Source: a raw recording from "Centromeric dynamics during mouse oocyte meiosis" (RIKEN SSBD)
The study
Confocal time-lapses of mouse oocytes in meiosis, covering SUMO, PIAS ligases, Sgo2 and PP2A at centromeres, and centromeric cohesion.

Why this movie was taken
It is one of several recordings of oocytes expressing tagged SUMO1, SUMO2 or SUMO3 in the conjugatable (gg) form, apparently to follow each SUMO in living oocytes; this one is SUMO3gg, going by the folder name. No drug or other treatment is mentioned. Left panel: fluorescence, maximum projection of 10 planes 2.7 µm apart. Green is tagged SUMO3 ("NG" in the file name probably means mNeonGreen); magenta is not named for this set, probably H2B-mCherry (chromosomes). Right panel: transmitted light, middle plane only. 0.085 µm per pixel, field 30 µm, so only part of the oocyte is seen. 63 frames, about 10 min apart, 0 to 619.8 min; 32 are missing and black. The stage at the first frame is not recorded. Whole-field jumps are probably the microscope re-centring. Images are smoothed, gamma 0.8, with fixed contrast per channel set for this movie alone, so a weak channel may show mostly background; bleaching is uncorrected. Depth is lost in the projection, so overlap of colours need not mean contact.
Question the movie was meant to answer (inferred): where is tagged SUMO3 in the oocyte relative to the chromosomes, and does its distribution change over the recording?

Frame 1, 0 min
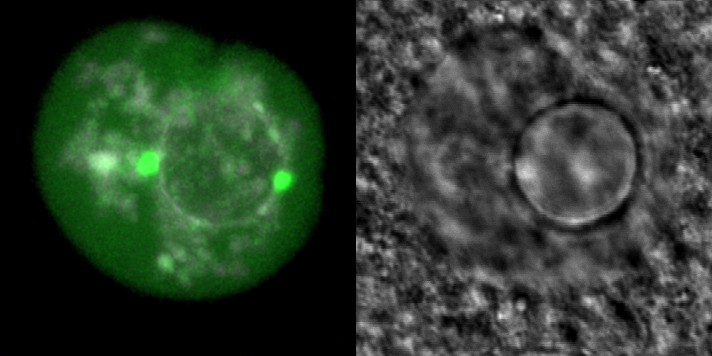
This is a fully grown mouse oocyte still arrested in prophase I, with its large nucleus, the germinal vesicle, intact. Tagged SUMO3 fills a sharply bounded nucleus about 24 µm wide while the surrounding cytoplasm is almost dark, so the envelope still keeps the two compartments apart. Transmitted light shows the smooth nucleoplasm within granular cytoplasm and a round nucleolus about 10 µm across.

The chromatin, probably marked by H2B-mCherry, lies in diffuse clumps and as a thin, partial rim around the nucleolus, so it has not yet condensed into separate bivalents. SUMO3 overlaps much of this chromatin, including one bright clump that may be a heterochromatic chromocentre. It is most concentrated in two bodies just under 2 µm wide at the nucleolar edge, where the chromatin signal is moderate, about half that of the bright clump. In growing oocytes, SUMO gathers in the nucleolus and pericentromeric heterochromatin, and PML bodies do not form (PMC9194678), so heterochromatin at the nucleolar rim is a candidate. The frame cannot identify the bodies, nor separate free from conjugated SUMO3.

SUMO is a small protein that ligases such as PIAS attach to target proteins and SENP proteases remove. When meiosis resumes, the envelope normally breaks down, chromosomes condense and a spindle forms. The movie should show whether SUMO3 then disperses with the nucleoplasm or stays with chromosomes, particularly at centromeres, where cohesion must be protected through meiosis I.

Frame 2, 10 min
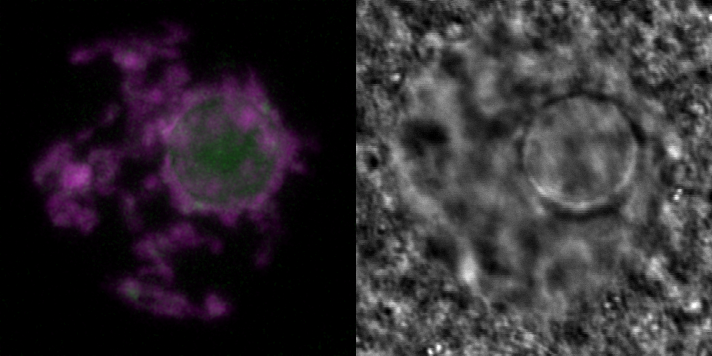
The oocyte is most likely resuming meiosis, with its nuclear envelope becoming permeable in these 10 minutes. SUMO3 has almost vanished from the nucleoplasm, while the chromatin signal remains, so bleaching or a lost focus is an unlikely cause. Released into the much larger cytoplasm, a nuclear pool would thin to near background. The envelope is unlabelled, but the clear region in transmitted light now has a more irregular edge, and granules have not yet filled it. The first note's "still arrested" was too firm: the oocyte was probably already near breakdown.

The loss of the soluble pool unmasks a second one, because weak SUMO3 still coats essentially all of the chromatin, well above the now nearly empty nucleoplasm, and is stronger over the nucleolus and its chromatin shell. This retained SUMO3 is probably conjugated to, or bound by, chromatin and nucleolar proteins that do not diffuse away. Both bright SUMO3 bodies are gone, which suggests they disassembled, perhaps through SENP deconjugation or loss of partner proteins. A few brighter patches on chromatin cannot yet be called centromeres.

Chromatin has gathered into more distinct strands and clumps, with a thicker shell around the nucleolus, consistent with early condensation; individual bivalents are not yet resolved.

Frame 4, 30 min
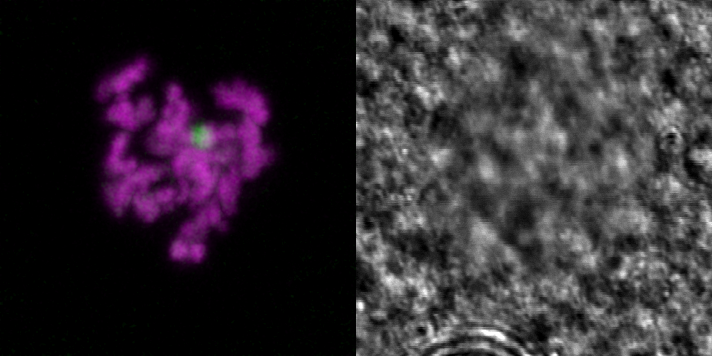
The oocyte has completed germinal vesicle breakdown and moved into early prometaphase I, which supports the earlier reading that its envelope was failing at 10 min. In transmitted light, granular cytoplasm now occupies the old nuclear area, and the round nucleolus has gone, as expected when CDK1 activity rises and nucleolar components disperse.

The chromosomes have condensed into thick, short rods and lobes, probably bivalents, though many still overlap. They have also drawn together from about 25 µm across to about 15-17 µm. Loss of the nucleolar scaffold, with cytoskeletal forces or early spindle microtubules pulling inward, could explain this, but neither is labelled.

SUMO3 still coats the whole chromosome set, while the surrounding cytoplasm is dark, so part of it stays bound to chromosomes as they condense. Fixed oocytes likewise show SUMO-2/3 gathered on chromatin after breakdown (PMC11496499). The nucleolar SUMO3 has been replaced by one compact focus, just under 2 µm wide, among the chromosomes. It only partly overlaps chromatin, so it could be a nucleolar remnant or a newly assembled SUMO-rich body; the missing frame hides its origin. Neither the even coat nor a single focus is the pattern expected if SUMO3 marked every centromere.

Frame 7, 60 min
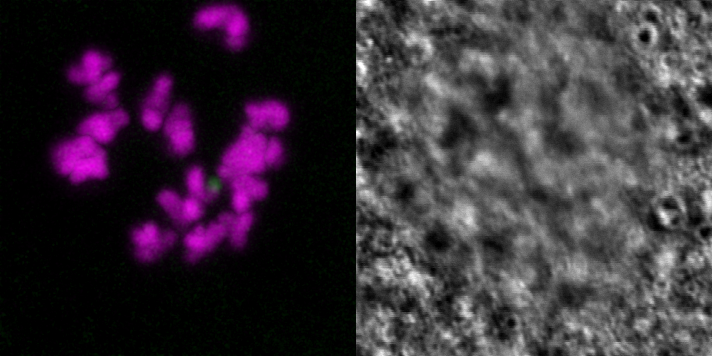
The oocyte is now spreading its chromosomes apart, so the inward gathering at 30 min was transient. The set has widened from about 15-17 µm to 20-22 µm, with many short, thick bivalents resolved around a nearly chromosome-free middle and one curved group lying well outside. In mouse oocytes, microtubules growing from acentriolar organising centres first form a ball and push chromosomes to its surface. That probably underlies this arrangement, and the smoother, granule-poor zone in transmitted light fits a spindle region excluding organelles, although microtubules are unlabelled. The chromatin signal is also brighter and sharper-edged, consistent with further compaction.

The chromosomes have meanwhile lost most of their SUMO3 coat: only a faint trace remains on them, while the cytoplasm has become slightly brighter. Bleaching would not brighten the cytoplasm, so deconjugation by SENPs or release of SUMO3-modified proteins is more likely. SUMO3 also remains in one focus, if it is the same body, but this has dimmed and shrunk to little over 1 µm. It sits in a gap beside chromosomes with little overlap, which favours a dissolving remnant or SUMO-rich body over a chromosomal site. No SUMO3 accumulation at centromeres is detectable yet.

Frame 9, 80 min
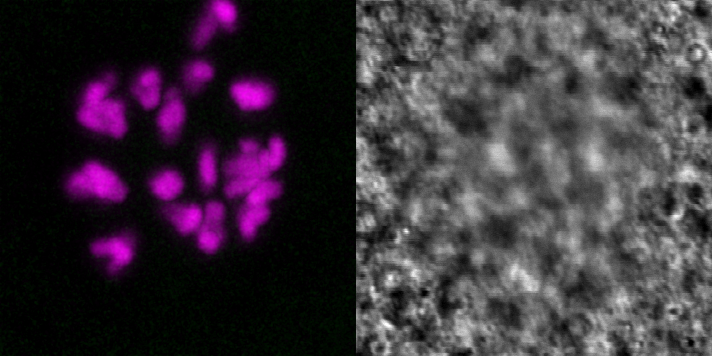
The oocyte has lost its last visible SUMO3 body while continuing to rearrange its bivalents in prometaphase I. The focus was already fading at 60 min, was barely above background at 70 min and is undetectable now. That progressive loss fits a dissolving remnant, perhaps as SENPs remove SUMO3 or its partners disperse, better than a stable chromosomal site. Drift beyond the imaged depth could contribute; bleaching is less likely, because cytoplasmic SUMO3 has not faded. The SUMO3 coat on the chromosomes is also nearly gone, with only a trace above the cytoplasm, and no centromeric SUMO3 has appeared in its place.

The chromosomes have separated into more distinct short rods and lobes, while some still overlap in a cluster on one side. They have moved without a common direction: a compact one and a rod now project into the formerly open middle, and no equatorial plate has formed. Early spindle microtubules are probably pushing and sliding bivalents over a roughly spherical array, in which case these two may lie above or below the centre.

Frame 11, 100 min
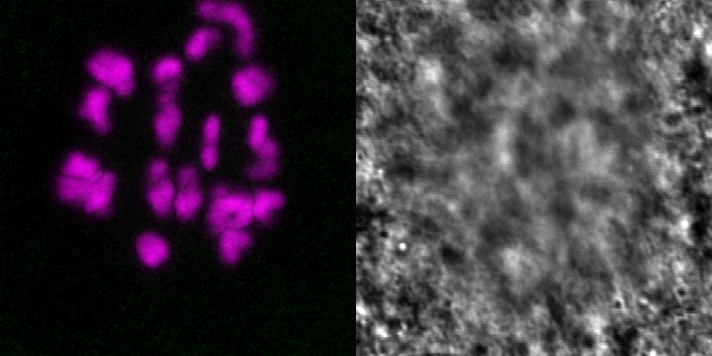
The oocyte is resolving its bivalents into separate units, and several now look like paired homologues in prometaphase I. The slim rod in the middle has a narrow waist between two equal lobes, and two neighbours below it are also two-lobed, as expected for homologues joined by a chiasma. A chromosome in the lower cluster encloses a small gap, perhaps a ring bivalent with two chiasmata, although overlapping chromosomes could look the same.

Several central bivalents share roughly the same long-axis direction, which may mean that spindle forces are starting to orient or stretch them. Rotation in the projection is an alternative, and stable bipolar attachment usually comes later in mouse oocytes. The set has hardly changed in overall width, still surrounds open gaps and has no plate, while the granule-poor zone persists.

SUMO3 stays undetectable, even on these well-resolved chromosomes, so the loss of its focus was not a brief flicker; a weak centromeric pool remains possible.

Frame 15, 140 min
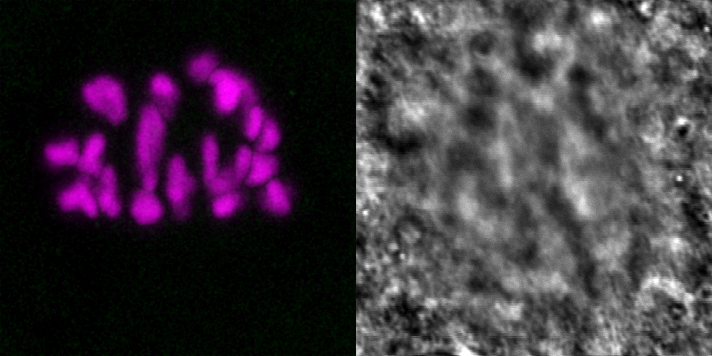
The oocyte is gathering its bivalents toward a broad equatorial belt, a step toward biorientation, but has not formed a metaphase plate. The chromosome set was still about 22 µm long at 110 min, but has since shortened to about 15 µm along one axis while staying about 20 µm wide across it. The outlying round bivalent has joined the others, and the curved group at the opposite end has been drawn in.

Several central bivalents lie parallel to the shortened axis, strengthening the suggestion that spindle forces orient them. The longest, about 7 µm, could be stretched, though overlapping chromosomes could look the same. Faint streaks along this axis in the granule-poor zone fit an elongating bipolar spindle, but prove neither microtubules nor stable attachments. In mouse oocytes, kinesins and microtubule sliding along chromosome arms help build such a belt before kinetochores attach stably. Rotation of an already flattened set remains possible.

SUMO3 remains undetectable, so this reorganisation brings no visible centromeric accumulation.

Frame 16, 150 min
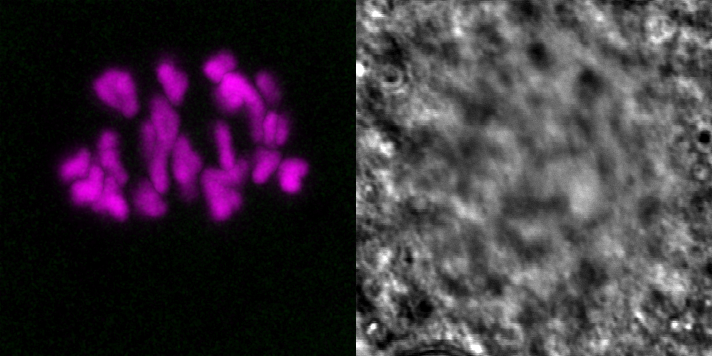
The oocyte is holding its bivalents in the broad belt without flattening it further, so this is continued prometaphase I. The set remains about 21 µm wide and 14-15 µm deep, while individual chromosomes shift by only a micrometre or two and in different directions. One dim chromosome now lies apart on the outer edge of the curved group, whereas several below the middle have bunched together. Such local back-and-forth suggests attachments that are still being made and corrected, though depth changes in the projection could mimic some of it.

Several central bivalents keep their shared long axis, so their orientation has now persisted, consistent with sustained spindle forces. The long central rod, however, now shows a second, slimmer chromosome alongside it, so its apparent 7 µm length at 140 min was probably partly overlap rather than stretch. The granule-poor zone persists, but its streaks are no longer clear, which weakens them as evidence for spindle fibres.

SUMO3 remains undetectable on the chromosomes.

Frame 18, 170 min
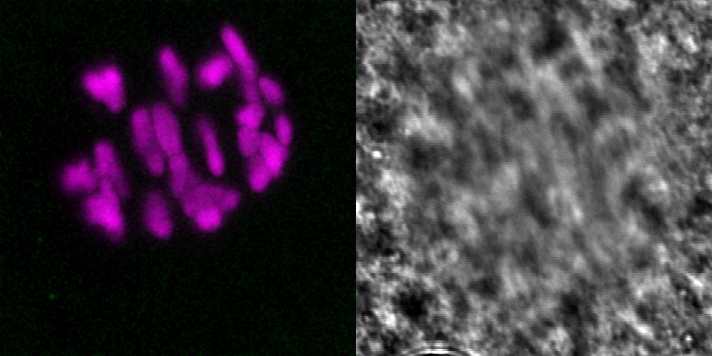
The oocyte is aligning its bivalents more strongly along one axis, which suggests a bipolar spindle is now pulling or sliding them lengthwise, still in prometaphase I. Most of the separate central chromosomes are slender, nearly parallel rods. In the formerly curved group, an outer chromosome now forms a straight rod on the same tilted axis, perhaps a bivalent stretched between opposite poles, though two chromosomes end to end could look the same. Fine streaks run parallel to these rods through the granule-poor zone, which restores some weight to the spindle-fibre reading that I weakened at 150 min.

The set has not flattened: it is now about 18 µm deep, up from 14-15 µm, and 19-20 µm wide. Bivalents are therefore orienting before they congress to a plate, although a tilted spindle could exaggerate the spread. The central pair has separated into two rods, confirming that its earlier length was partly overlap.

SUMO3 remains undetectable on chromosomes, including the ends of these rods.

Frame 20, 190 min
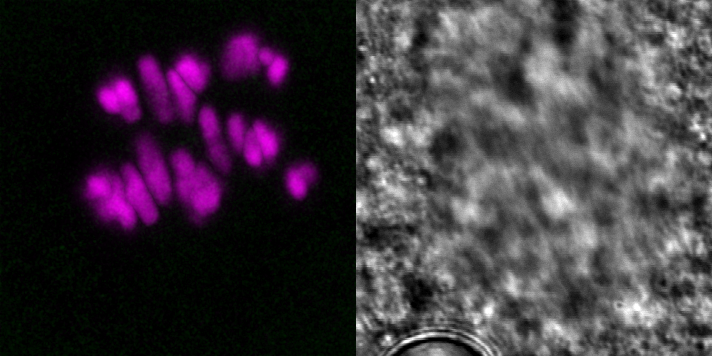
The oocyte is opening its bivalents into two bands while keeping most of them lengthwise along the same tilted axis, so orientation persists but alignment at an equator is still incomplete. At 180 min the central bivalents were still bunched; by 190 min a chromosome-poor gap runs between the bands, bridged on one side by a slender rod and its neighbours. The bands could be near and far sides of a ring-shaped prometaphase belt, encircling the spindle and seen obliquely. They are probably not separating homologues: rods about 6 µm long, like those before, remain within each band, and anaphase I normally comes hours later.

The formerly curved group has scattered. Its outer rod detached, swung outward and bent at 180 min, which favours an overlapping chain over one bivalent stretched between poles at 170 min. A lone chromosome at the margin shows that congression is unfinished.

The granule-poor zone persists with less distinct streaks, and SUMO3 remains undetectable on chromosomes.

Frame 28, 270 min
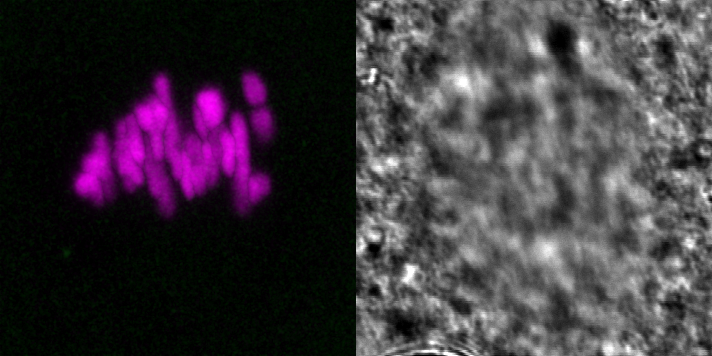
The oocyte has drawn its bivalents into one compact belt across the spindle axis, the closest it has come to a metaphase plate, though it is still in late prometaphase I. The two bands persisted at 200 min; by now the gap between them has closed, and the set has shrunk from about 20 by 17 µm to 17 by 12 µm. Merging supports the bands having been sides of one belt rather than separating homologues, although a change in viewing angle could contribute, and missing frames hide the path.

Most bivalents lie parallel, and some rods reach about 8 µm, as expected if kinetochores pull homologues toward opposite poles while chiasmata and cohesin resist. End-to-end overlap could exaggerate their length. A two-lobed chromosome remains off the belt, so alignment is incomplete.

SUMO3 remains undetectable on chromosomes. A tiny faint speck in the cytoplasm, also present at 200 min, is too weak to interpret.

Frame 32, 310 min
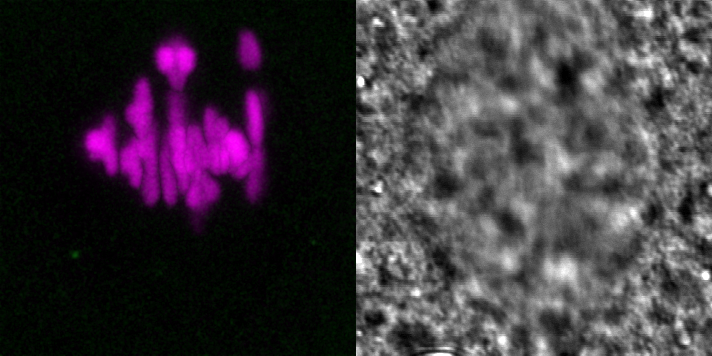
The oocyte is keeping most bivalents lengthwise in the belt but has lost some alignment, so late prometaphase I continues. The belt is about 15 µm wide, and its rods are nearly parallel, consistent with sustained bipolar tension. A paired-lobe chromosome at the belt's edge moved about 4-5 µm poleward, mostly by 290 min. Its lobes face outward and its tapered end points back at the belt, as could happen if both homologues attached to one pole with their chiasma trailing. Overlapping chromosomes could look similar. Such attachment errors are common at this stage and are usually corrected.

The off-belt "two-lobed chromosome" at 270 min was probably two bodies: they drew apart by 290 min, and one now lies alone. Whether it is a bivalent seen end-on or an unpaired homologue is unclear. No coordinated split suggests anaphase.

SUMO3 remains undetectable on chromosomes. The cytoplasmic speck is now clearer and persistent, perhaps a small SUMO3 aggregate or autofluorescence.

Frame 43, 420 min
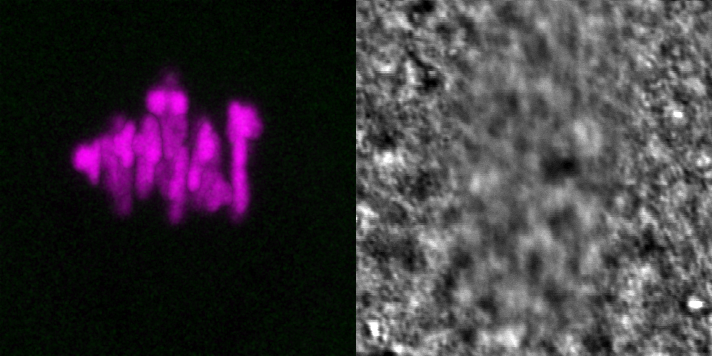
The oocyte is drawing its stray chromosomes back into the belt and approaching metaphase I, with alignment still incomplete. The set has shortened along the spindle axis from about 17 to 12-13 µm while staying 15-16 µm wide. The lone body was already nearing the belt at 330 min; a bright lump now caps the edge rod, so it has probably rejoined, though overlap in depth could look the same.

The paired-lobe chromosome still protrudes but has moved back by roughly 2-3 µm. A faint tip now extends poleward from its lobes, with a rod below. This weakens my same-pole attachment reading at 310 min: it may be a cross-shaped bivalent pulled toward both poles.

The granule-poor zone has become narrower and longer, with streaks parallel to the rods, as an elongated bipolar spindle would produce. Homologues show no coordinated separation, so anaphase has not begun.

SUMO3 remains undetectable on chromosomes. The cytoplasmic speck, fainter at 330 min, is no longer seen and may have left the imaged volume.

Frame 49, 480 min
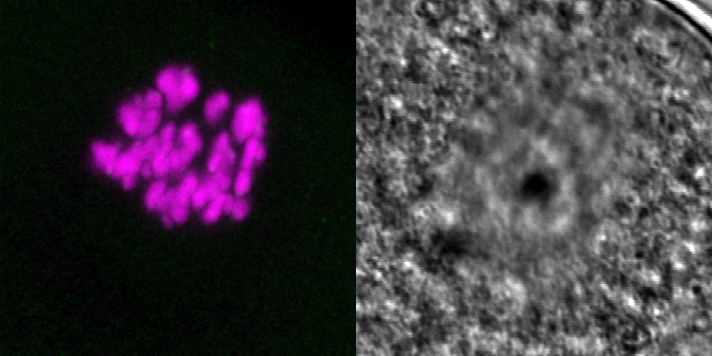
The oocyte is probably tilting its spindle while bringing it nearer the cortex, with homologues still joined in late prometaphase or metaphase I. At 450 min the bivalents still formed a side-on belt of parallel rods; by 480 min they look shorter and spread over about 15 by 14 µm. The granule-poor zone has become rounder and lost its streaks, as in a more end-on view. Two clean homologue groups are absent, so anaphase is less likely. The oocyte edge now lies nearby, consistent with actin-driven spindle migration, although re-centring could contribute.

The paired-lobe chromosome now stands clear of the rod below, so my cross-shaped reading at 420 probably included an overlapping chromosome.

SUMO3 is returning to the chromosomes as small discrete foci. They are barely detectable at 450 min and clear by 480 min, when about ten lie on bivalents while the much larger cytoplasmic area holds only one or two. They do not follow chromatin brightness, so they are not bleed-through. SUMO-2/3 is described as concentrated at centromeres (PMC4616058), so foci on many bivalents are plausible centromeric sites, though no centromere marker is present and they cannot be assigned to chromosome ends. Cytoplasmic SUMO3, which stops at the oocyte edge, is also rising slowly, so a growing pool or a spindle nearer the surface could contribute.

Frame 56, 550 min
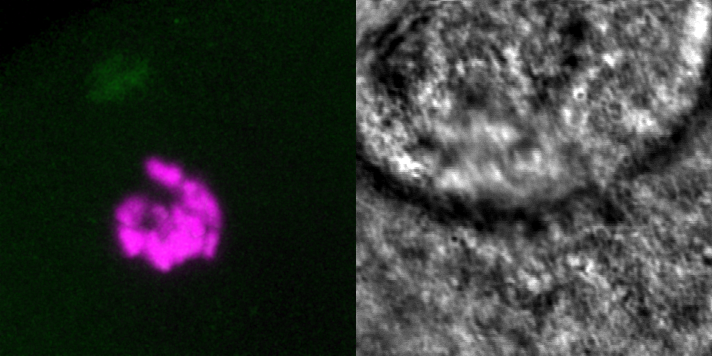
The oocyte has most likely passed through anaphase I and is extruding its first polar body, though the missing frames hide homologue separation. At 500 min about 20 units were spread over 15 µm, as expected for bivalents seen nearly end-on, which supports the tilt inferred at 480 min. The chromosomes now form one compact, partly open ring about 9 µm across, plausibly one homologue set. A deep, curved boundary in transmitted light overlies them, separating a rounded compartment from the remaining cytoplasm. The partner set is not visible and may lie outside the imaged volume; which compartment holds this set is unclear.

SUMO3 has strengthened on the chromosomes. Its foci were more numerous at 490-500 min, many bivalents carrying one or more, and it now covers the whole compact set, brighter than before and no longer resolved into separate points. Fixed oocytes also show SUMO-2/3 on anaphase I chromosomes (PMC11496499).

SUMO3 also forms a diffuse patch about 5 µm wide, some 12-13 µm from the chromosomes and without chromatin signal. It could mark the spindle midzone, where homologue separation leaves overlapping microtubules, but neither microtubules nor the partner set confirms this, and that fixed-oocyte study saw no SUMO-2/3 in the midzone. Cytoplasmic SUMO3 is also brighter.

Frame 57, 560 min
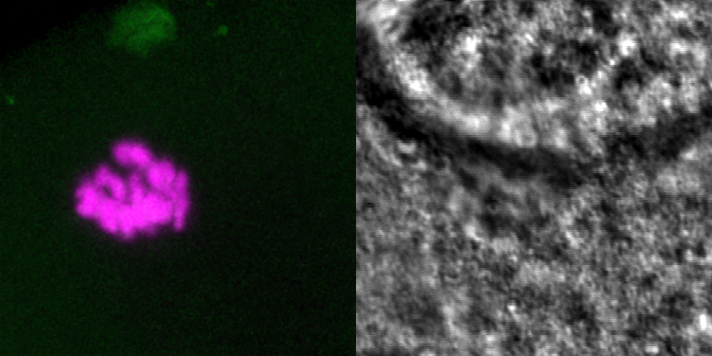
The oocyte is probably completing polar-body formation and keeping its retained chromosomes condensed for meiosis II. The chromosome set remains a single cluster about 9-10 µm across, slightly flatter, with individual units clearer around small gaps. It has not decondensed, as expected because oocytes normally skip nuclear reformation between the two divisions.

The curved boundary now lies between this set and the rounded compartment, which favours the set being on the main oocyte side. Depth leaves this uncertain, since transmitted light shows only one plane.

Away from the chromosomes, SUMO3 has strengthened into a rounder patch about 5 µm wide, still without chromatin, and its spacing from them has grown from about 12-13 to 14 µm. This could be SUMO3 accumulating on, or compacting with, late midzone microtubules as the spindle elongates. However, the patch overlies the rounded compartment rather than the boundary, which weakens my midzone reading at 550 min; a SUMO-rich structure in a polar body is an alternative.

SUMO3 also persists on the chromosome set itself. It is stronger, even relative to chromatin, on the side facing away from the patch, where centromeres would lead if the patch marks the midzone. It is still too diffuse to resolve centromeres, and thicker chromatin on that side could exaggerate the difference.

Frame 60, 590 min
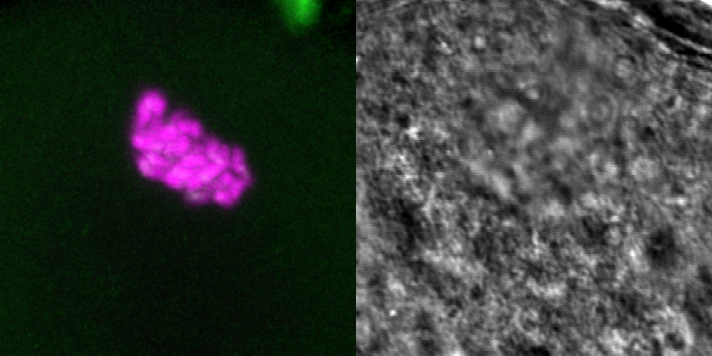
The oocyte is probably finishing cytokinesis, and SUMO3 now marks two places: the division boundary and discrete foci on the retained chromosomes. The patch away from the chromosomes lies at the oocyte margin beside the dark boundary seen in transmitted light, instead of over the rounded compartment, and is much brighter. The field cuts it off, so its width cannot be judged. A midzone gathered into a midbody would end up here, so this restores weight to the midzone reading I weakened at 560 min. Unlabelled microtubules and the still unseen partner set leave it unproven.

The retained chromosomes have packed into an oblong plate about 12 by 6-7 µm, still condensed. Its broad face points toward the boundary SUMO3, roughly 15 µm away, with a smoother zone between, as expected across a late anaphase or telophase I spindle. A metaphase II plate is not yet established.

On this plate, the diffuse SUMO3 has resolved into about 15 foci, the brightest roughly four times the cytoplasmic level on the display scale. Most lie on the half facing away from the putative midbody, where centromeres would lead in anaphase I, and their number is near the 20 expected for one per dyad. Centromeric or pericentromeric SUMO3 is therefore the likeliest reading, though a centromere marker is needed.

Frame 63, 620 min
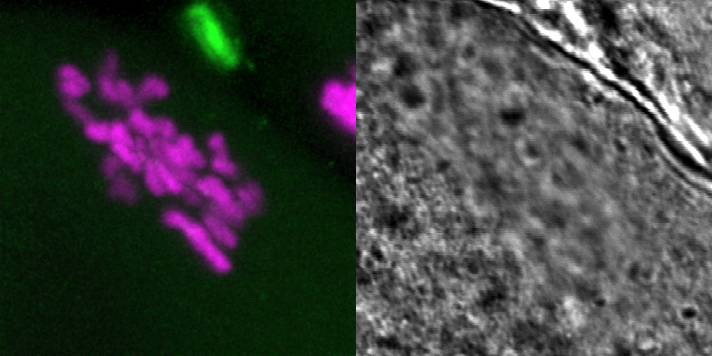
The oocyte has separated its homologues and is beginning to rearrange the retained set, probably for meiosis II. A second chromatin mass now enters view beyond the dark boundary, very likely the polar-body set, which strongly supports the anaphase I inferred at 550 min. The retained plate has loosened steadily, from about 12 µm long at 590 min to 15 at 600, 19 at 610 and 22-23 µm now, roughly parallel to the cortex. Individual rods and lobes have separated; these are probably dyads, sister chromatids held at centromeres after arm cohesin is lost. Meiosis II spindle microtubules may be spreading them, but no aligned plate exists.

SUMO3 forms a bright bar about 6-7 by 2 µm, lying along the oocyte-polar body boundary. This position strengthens the midzone-derived midbody reading, although the bar is offset sideways between the sets and microtubules are unlabelled. It could be a flattened, disc-shaped midbody seen edge-on.

The chromosomal SUMO3 foci were still clear at 600 min, weaker at 610 min and almost gone now. They have dimmed individually rather than merely spread out, while cytoplasmic SUMO3 kept rising, so bleaching is an unlikely cause. SUMO3 probably leaves these sites, by deconjugation or loss of its partners, as the retained set reorganises.

